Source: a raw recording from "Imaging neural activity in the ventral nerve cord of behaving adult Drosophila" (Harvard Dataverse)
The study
The authors open the dorsal thorax of adult flies to image nerve cord neurons by two-photon microscopy while the legs remain free to move on a spherical treadmill.

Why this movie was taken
It is one whole trial of many, not chosen for its content, collected to assess Moonwalker Descending Neurons (MDN); earlier work showed that artificially activating them makes flies walk backwards. Tethered adult female, MDN > GCaMP6s, tdTomato. Left: x-z cross-section of the neck connective (0.145 µm/px horizontally; vertical is depth, scale unknown, spots elongated by optics). Cyan: GCaMP6s (calcium); red: tdTomato (activity-independent); white: both. Spots are not individually identified and may include other axons; the fly's left/right is unrecorded. Shifts or changes shared by both colours suggest tissue motion, which is not corrected. Right: simultaneous infrared side view; yellow is a computed tint on pixels that moved; black where video is missing (it covers 1.0-289.5 s). 300 frames, 0.968 s apart, 0-289.5 s; neural frames average 2 scans. Each behaviour frame is one snapshot, so steps and walking direction are not resolved. Air puff at 98.9 s.

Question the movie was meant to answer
Does calcium in these axons change over the trial, and is any change related to the fly's movements?

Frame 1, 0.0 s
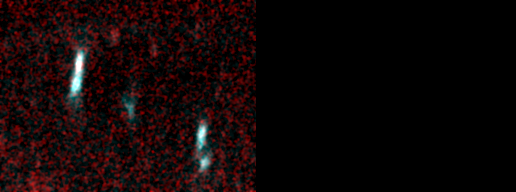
Moonwalker Descending Neurons carry walking commands from the brain to the leg circuits of the ventral nerve cord, and their axons must pass through the neck connective, cut here in cross-section. Earlier work describes two MDNs per brain hemisphere, whose activation drives backward walking. When such a neuron fires, calcium enters through voltage-gated channels and GCaMP6s brightens, then fades over about a second or more, so the signal reports recent bouts of firing rather than single spikes. tdTomato in the same axons does not follow calcium, so a GCaMP6s rise without a matching tdTomato rise is the evidence for activity. The trial asks whether such rises occur spontaneously or after the air puff, and whether they accompany movement.

At the start, two strongly labelled axon profiles lie on opposite sides of the connective, with a much fainter one between them. One bright profile is a continuous streak stretched in depth by the optics; the other divides into two spots, possibly two neighbouring axons. Both reporters are present in the bright profiles, but their balance in one frame may reflect expression and resting calcium, so it does not show that the axons are firing. The fly's behaviour is not yet recorded, so this is only a neural reference point.

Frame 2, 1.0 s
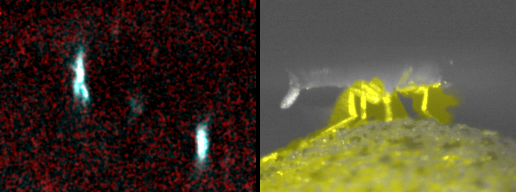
The fly is probably moving its legs on the ball, and the connective moves with it, but the axons show no calcium rise that can be separated from that motion. The movement tint covers several legs and much of the ball. Because this is the first behaviour frame, it cannot show when the movement began, or whether the fly is walking or in which direction.

Both strong axon profiles change shape within a second: the continuous one now looks forked, while the divided one has fused into a single streak. GCaMP6s and tdTomato still overlap closely in both, and axons do not remodel this quickly, so the tissue probably shifted during the scan, perhaps pulled by leg or body movement. The split at 0.0 s is therefore weak evidence for two neighbouring axons. The faint middle profile is dimmer, but too weak for that to be read as a fall in calcium.

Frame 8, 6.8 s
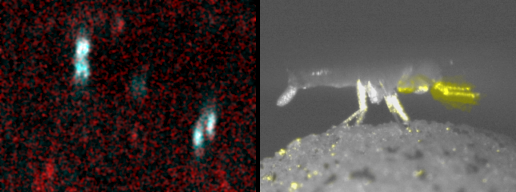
The fly goes from locomotion on the ball to standing with one pair of legs active, while both strong axons keep a steady, GCaMP6s-rich balance. Up to 4.8 s, changing leg postures and a motion-blurred ball indicate stepping, probably walking, though the direction is unresolved. By 6.8 s the ball is nearly still, two leg clusters are planted, and the legs at the other end of the thorax extend together, blurred at the tips. These are probably forelegs, set apart from the others, rubbing in a grooming bout.

Both axon profiles keep bending, splitting and fusing, but their GCaMP6s-to-tdTomato balance stays high and nearly level across the stop. The paired streaks may be neighbouring axons, or one axon doubled by averaging two scans of moving tissue. The faint middle profile stays weak. Two readings remain open: the axons may be at rest with a naturally strong GCaMP6s signal, or they may be firing steadily through walking and the stop. A low-calcium reference is still missing, so the lack of a fall does not show that walking was free of MDN firing.

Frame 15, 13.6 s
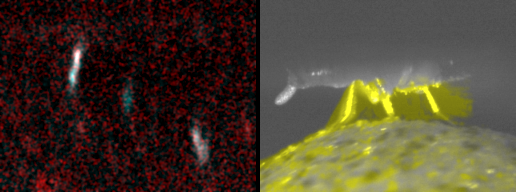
The fly resumes locomotion in bouts, while calcium in both strong axons begins a shared fall. By 7.7 s the extended forelegs have left their grooming-like posture and a leg is back on the ball, so that bout was brief. Changing leg postures and a blurred ball indicate stepping through 9.7 s. At 10.6 s the ball is nearly still, the hind and middle legs stand and the forelegs are off the ball again, probably another short grooming bout; the pause lasts through 11.6 s and stepping returns by 12.6 s. Walking direction remains unresolved.

GCaMP6s stays strong relative to tdTomato through 10.6 s, then declines in both axons together, by nearly a third at 13.6 s. The fall starts during the pause and continues once the legs step again, which fits calcium clearing after earlier firing. It also suggests that the GCaMP6s-rich balance since the start was raised calcium rather than a fixed feature of expression. The profiles narrow and dim somewhat, so tissue motion may contribute. The middle profile stays weak and mostly GCaMP6s; with so little tdTomato for reference, its small fluctuations cannot be read as firing. The new stepping therefore begins without a calcium rise.

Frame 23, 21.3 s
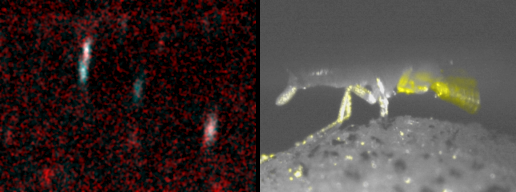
The strong axons first reach low calcium during stepping, then show a clear shared rise late in a locomotor bout, before the fly stops and probably grooms with its forelegs. At 14.5-15.5 s both are tdTomato-biased, at about half the GCaMP6s balance of 13.6 s, although the ball is moving fast by 15.5 s; this gives the low reference missing so far. Stepping continues through about 17.4 s. GCaMP6s gains strongly in one axon at 17.4 s and in both by 18.4 s, to about two and a half times the low, while the ball slows. It is still raised at 19.4 s, when the ball is nearly still and the forelegs are off it. By 21.3 s the other legs stand, one axon has returned to a tdTomato-biased balance, and the other keeps some GCaMP6s bias at one end.

A firing bout on both sides fits this rise and decay, perhaps linked to slowing or to unresolved backward steps. All three profiles double in a similar direction at 17.4 s, so the paired streaks are better explained by averaging two scans of moving tissue than by neighbouring axons. Such motion dims both reporters together, so it poorly explains a change in their balance. Grooming itself brings no sustained rise.

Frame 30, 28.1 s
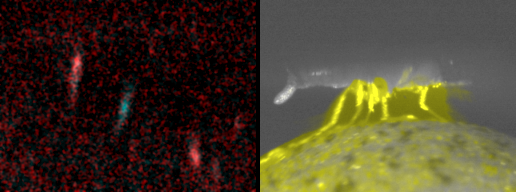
The strong axons finish returning to a low-calcium balance while the fly grooms, and stay there when it steps again. From 21.3 to 25.2 s the hind and middle legs stand while the forelegs sweep in front of the body, probably rubbing. In this relatively still tissue, the axon that had kept some GCaMP6s bias loses it, and both become tdTomato-dominated. Decay after the 17.4-18.4 s rise would produce this, which modestly strengthens the case for a real firing bout. The middle profile keeps its GCaMP6s, so the loss is not a general failure to detect the sensor.

The forelegs return toward the ball by 26.1 s, the other legs join by 27.1 s, and by 28.1 s fast ball motion indicates vigorous stepping, its direction unresolved. Neither strong axon gains GCaMP6s, so this restart probably lacks strong MDN firing. The middle profile looks brighter at 28.1 s, but all three profiles have shifted together and two were doubled at 27.1 s, so tissue motion could explain that.

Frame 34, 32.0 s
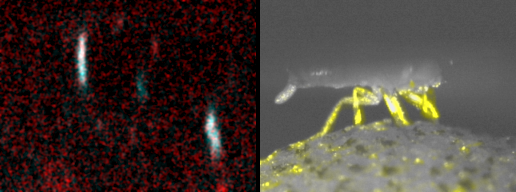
Calcium probably rises in both strong axons during this stepping bout, the clearest such change so far. They are still tdTomato-dominated at 29.0 s. GCaMP6s then gains on tdTomato at 30.0 s, more clearly at 31.0 s, and by 32.0 s both axons carry strong GCaMP6s along most of their length. A build-up over about three seconds on opposite sides of the connective suggests renewed firing in both axons, perhaps driven by shared input from the brain. The middle profile does not brighten, which argues against a general gain in GCaMP6s detection. Motion still contributes: one strong axon and the middle profile double at 31.0 s, and tdTomato also looks stronger at 32.0 s.

The fly keeps changing leg posture, while the ball slows by 30.0 s, blurs again at 31.0 s, and is nearly still at 32.0 s with several legs planted. As at 17.4-18.4 s, the rise comes late in a bout, near slowing, rather than at its restart. Brief backward steps or a braking signal could explain this, but direction is unresolved.

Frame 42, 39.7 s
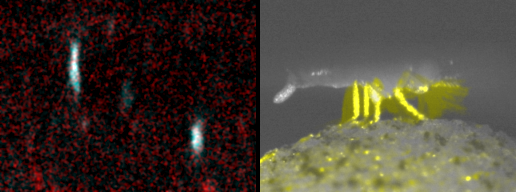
Calcium probably stays raised in both strong axons while the fly steps again, so the rise that built up by 32.0 s was not just a brief signal near slowing. GCaMP6s remains strong relative to tdTomato through most of the interval, highest in both axons from 33.9 to 35.8 s, and is still high at 39.7 s. Several seconds is longer than decay from one short burst would easily explain, so firing probably continued or recurred on both sides. A partial dip at 37.8 s affects both axons just after a phase of fast ball motion. The profiles are smeared or doubled then, so it may be a short pause in firing or partly a motion effect.

Leg postures change in every frame and the ball moves fast at 36.8 s, consistent with walking of unresolved direction. This weakens my earlier link to slowing or braking as the only trigger; backward steps, or a more general walking or arousal state, remain possible. At 34.9 s all three profiles double, again indicating tissue movement between averaged scans. The middle profile stays faint, without a matching rise.

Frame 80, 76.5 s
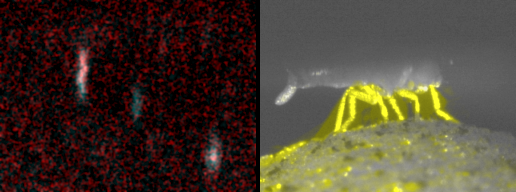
The strong axons go through two more shared calcium rises, one during stepping and one ending in a stop, so MDN activity comes in episodes rather than with every walking bout. Calcium is still high as the fly stops with its forelegs raised at 40.7 s, falls to about half by 43.6 s, and rises again at 45.5-46.5 s during stepping. By 50.3 s, just after another stop, both axons are low, and they stay low through repeated stepping to 61.0 s.

GCaMP6s then rises more than threefold in both axons between 60.0 and 62.0 s, while the fly is still stepping, and peaks at 62.9-63.9 s as the ball stills and the forelegs extend, probably grooming. The middle profile does not brighten to match. Firing therefore began shortly before the stop. Calcium then decays over the next few seconds of stillness, close to baseline by 68 s, as expected if firing ended near the stop rather than holding the fly still. In other work, MDNs are synaptically connected in adults to Pair1 neurons, whose activation arrests forward walking (PMC8298091), so a stop-related burst is plausible.

The fly stands nearly motionless at 70.7 s with both axons low. As it steps again, GCaMP6s gains modestly on both sides by 76.5 s.

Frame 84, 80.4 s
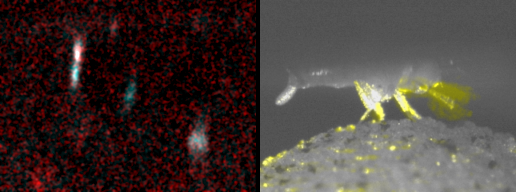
The fly alternates quickly between stepping and standing with its forelegs active, while calcium climbs gradually in both strong axons. Leg posture changes through 77.5 s; by 78.4 s the ball is nearly still, the hind and middle legs stand and the forelegs reach forward, blurred. The fly steps again at 79.4 s, with little ball movement, and by 80.4 s the forelegs sweep off the ball, probably grooming.

GCaMP6s rises by about half relative to tdTomato over these three seconds, earlier in one axon and catching up in the opposite one by 80.4 s. The blur of that opposite axon makes its gain look weaker than its balance with tdTomato shows. The middle profile also brightens at 80.4 s, so a small motion contribution is possible, but it did not climb steadily with the axons. Probable firing on both sides therefore accompanies two closely timed stops. The build-up is slower than at 62 s and spans the short stepping phase between the stops, so it may reflect a lasting tendency to halt or hesitate rather than a single braking signal.

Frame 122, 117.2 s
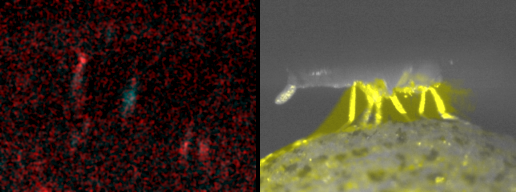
The strong axons go through two shared calcium rises before the air puff and a third that coincides with it. Calcium peaks at 82.3 s as the fly stops, then falls to about a third of that peak by 86.2 s while the forelegs groom. It rises again as the fly steps from 92 s, reaches a plateau by 94.9 s, and drops to about 0.6 of that level by 96.8 s, while the fly stands with its forelegs extended. Calcium is thus falling or low just before the puff.

The neural frame that begins at 98.8 s includes the puff at 98.9 s. In it GCaMP6s climbs in both axons, and by 99.7 s it has more than doubled from 97.8 s. In the same frame the standing fly bursts into vigorous movement and its abdomen jerks, so the puff probably startled it and may have evoked or boosted the firing. One puff cannot prove this, since rises as steep occur without it. Raised calcium then lasts about seven seconds, through stepping and a brief stop at 104.6 s. From 109 s both axons are low during vigorous stepping, and they stay low at another stop with forelegs raised at 115-116 s. The middle profile keeps its GCaMP6s, supporting a real fall. Neither walking nor standing alone predicts calcium.

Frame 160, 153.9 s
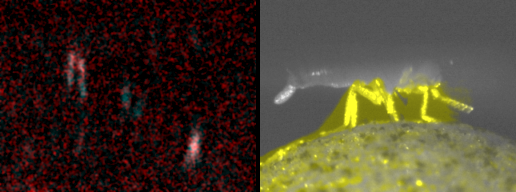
The strong axons start this interval at low calcium, then undergo a modest shared rise that peaks as the fly stops. At 123.0 s both are single, sharp in tdTomato and nearly devoid of GCaMP6s while the fly steps vigorously, so the low calcium at 117.2 s was real rather than a product of doubling. GCaMP6s returns in both from 128.7 s as the stepping slows, and is highest at 130.7-131.6 s, when the ball is still, the hind and middle legs stand and the forelegs are extended, probably grooming. The middle profile keeps a similar signal. Firing on both sides probably began before the stop, as at 62 s, but more weakly.

Calcium eases during the stop and stays intermediate when the legs step again at 135.6 s, with the hind legs reaching back and the forelegs folded beneath the body. Another stop at 139.4 s brings no rise. By 143-145 s, during vigorous stepping, both axons are low, and a small further gain at 151-152 s has partly faded by 153.9 s. Walking vigour thus does not set the calcium level, and any puff-related activity had ended well before this rise.

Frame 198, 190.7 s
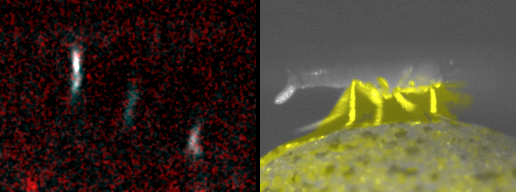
The strong axons undergo two shared calcium episodes long after the air puff, so MDN activity recurs without that stimulus. The first builds from about 159 s while the fly steps, peaks at 161.7 s with GCaMP6s strong on both sides, and stays high as the ball slows and the forelegs lift off it at 163.6-164.6 s. It then falls to a low by 168.4 s, and the axons remain low through 170.4 s of vigorous stepping. Again calcium rises before a stop and is gone once fast walking resumes.

The second episode starts at 171.3 s, rises more than threefold within two seconds during stepping, and is much longer. GCaMP6s is high in both axons from 172.3 to about 188 s, across slow phases such as 178.2 s, when the legs stand in a compact posture, and phases of vigorous stepping such as 184.9 s. The middle profile does not brighten to match, favouring firing over a general gain in detection, although profiles double in several frames. Firing must have persisted or recurred over those seconds, perhaps reflecting a lasting descending drive or unresolved backward steps. At 190.7 s, with the legs still moving, both axons are somewhat lower, one more so than the other.

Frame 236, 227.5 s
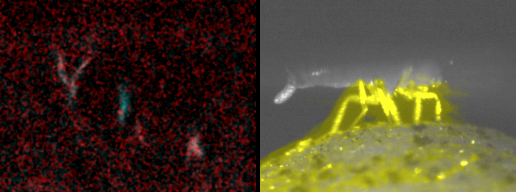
The long shared calcium episode declines unevenly over about twenty seconds, and a new brief episode follows as the fly slows to another stop. GCaMP6s stays raised in both strong axons through 198.5 s, including a stop at 194.6-195.5 s, dips around 201-202 s, and is raised again from 204 to 208 s as the fly slows and then stands with its forelegs sweeping off the ball. It falls after that stop, but not equally: one axon is already low by 212 s, the other only by about 215 s. A partial rise at 216-217 s is likewise stronger in the second axon. Activity on the two sides is therefore strongly shared but not identical in strength.

Both axons are tdTomato-biased at 221.7 s. GCaMP6s then doubles on both sides by 223.6 s, as the fly steps, and stays high at 224.6 s, when the ball is nearly still. By 227.5 s it is low again with stepping resumed. Profiles double in several frames, and a faint tdTomato-biased profile now appears beside the middle one, probably another neurite brought into the plane by tissue shift. The middle profile keeps its GCaMP6s throughout, so the changes in the strong axons are probably real.

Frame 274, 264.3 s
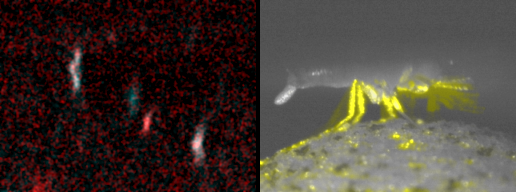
The strong axons stay at low calcium through about fifteen seconds of stepping, then enter another strong shared episode. From 228 to 245 s both are tdTomato-dominated although the legs keep changing posture and the ball is mostly moving fast. GCaMP6s gains modestly in both from 245.9 to 249.7 s, beginning near a slower phase, and falls back by 251.7 s, so a weak firing bout is likely.

Between 253.6 and 254.6 s GCaMP6s more than doubles on both sides, and it peaks at 256.5 s, among the highest levels of the trial. The fly slows as this happens, without fully stopping, then steps vigorously at 258.5 s while calcium is still high. The middle profile does not brighten, and where one axon doubles at 256.5 s both copies are rich in GCaMP6s, so tissue motion does not explain the rise. Calcium then declines during fast stepping to about half the peak or less by 262-263 s.

By 264.3 s the ball is nearly still, the hind and middle legs stand and the forelegs sweep forward, probably grooming; GCaMP6s is slightly higher again in both axons. The intermittent neighbour of the middle profile is now sharp but almost purely tdTomato, consistent with another neurite moving into the plane and not sharing this activity.

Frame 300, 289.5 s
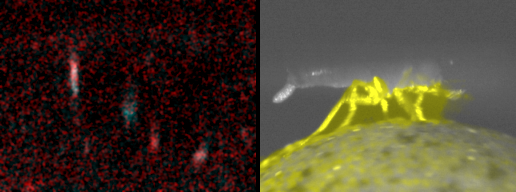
The strong axons fall to low calcium within about four seconds and finish the trial mostly low. By 268.2 s both are tdTomato-dominated as the fly steps again, while the middle profile keeps its GCaMP6s, so firing probably ended around the restart. GCaMP6s regains only modestly on both sides at 275-277 s as the ball slows and the forelegs extend, probably grooming, and is lower again once the ball is still at 277.9 s. Neither vigorous stepping at 280.8 s nor a slow phase at 285.6 s brings a clear rise, and both axons are still low during stepping at 289.5 s.

Across the trial, these axons show shared, seconds-long calcium episodes, most of them without the puff. They are not tied to walking or standing as such, but they cluster around stops: calcium tends to be raised in the last second or two of a bout, is highest near the stop, and decays if the fly stays still. At roughly a quarter of stops, such as the one at 277.9 s, calcium is low, and some episodes outlast several bouts. A signal that slows or halts forward walking would fit, and so would brief backward steps just before a stop; fast walking direction is unresolved, so these cannot be separated here.

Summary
Moonwalker Descending Neurons send axons from the brain through the neck connective to leg circuits in the nerve cord. Firing admits calcium and brightens GCaMP6s, while tdTomato provides a calcium-independent reference. Two strong axon profiles on opposite sides of the connective began with raised GCaMP6s, which fell from about 11 to 15 s. Shared episodes of seconds followed, with peaks near 18, 34, 46, 63, 82, 95, 100, 162, 175, 224 and 256 s; the one starting at 171 s declined only after about 208 s. A weaker rise peaked near 131 s. Between episodes both axons became tdTomato-dominated, as at 123.0 s and at the end, although the fly was stepping. GCaMP6s in the strong axons was about four times brighter in high than in low periods, while tdTomato differed by about a fifth and the middle profile did not change. Tissue motion repeatedly bent or doubled profiles but does not explain these changes in balance.

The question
Partly answered. Calcium does change: the GCaMP6s-to-tdTomato balance varies about fivefold and is strongly correlated between the two axons (r = 0.92), far more than tdTomato alone (r = 0.37). It is not a signal of leg movement as such, since it is low during much vigorous stepping (123.0, 170, 289.5 s) and high during some (184.9, 258.5 s). It is related to stopping. Averaged over 20 stops, the balance rises one to two seconds before the ball stills, is highest near the stop, and then decays; calcium was low at about a quarter of stops (for example 115.2 and 277.9 s). A stop-related rise also appears in three other recordings from this dataset, two of them from the same other fly, though with different duration. The puff at 98.9 s coincided with a jerk of the body, a burst of movement and a sharp calcium rise from a falling level, so it may have evoked or boosted firing, but one puff cannot show this. Direction during fast walking remains unresolved. In slow phases the ball surface more often moved headward when calcium was high, as in backward steps, but turning could do the same and the other recordings did not clearly repeat it. The spots are unidentified.

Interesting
The strong axons rise and fall together across the connective. This could mean shared brain input or coupling between sides; other work finds gap junctions between MDN cell bodies that let them fire synchronously (PMC13001486). I am confident of the synchrony, not of its cause. Knocking down Innexin 8 in MDNs while imaging both axons would test coupling.

Calcium rises ahead of stops. In other work MDNs synapse with Pair1 neurons in adults, and Pair1 activation arrests forward walking (PMC8298091), so MDN bursts could help end a forward bout even when little backward walking follows. Confidence is moderate for the timing, low for the cause. Ball-rotation tracking would separate braking from brief backward steps; silencing MDNs or Pair1 would test whether stops become rarer.

The middle profile keeps its GCaMP6s when the strong axons lose theirs, and a tdTomato-biased neighbour appears from about 213 s. They may be other neuron types, or axons with different reporter expression. Their independence is fairly likely, their identity unknown. Sparse labelling with tracing, or split-GAL4 lines restricted to MDNs, would identify them.

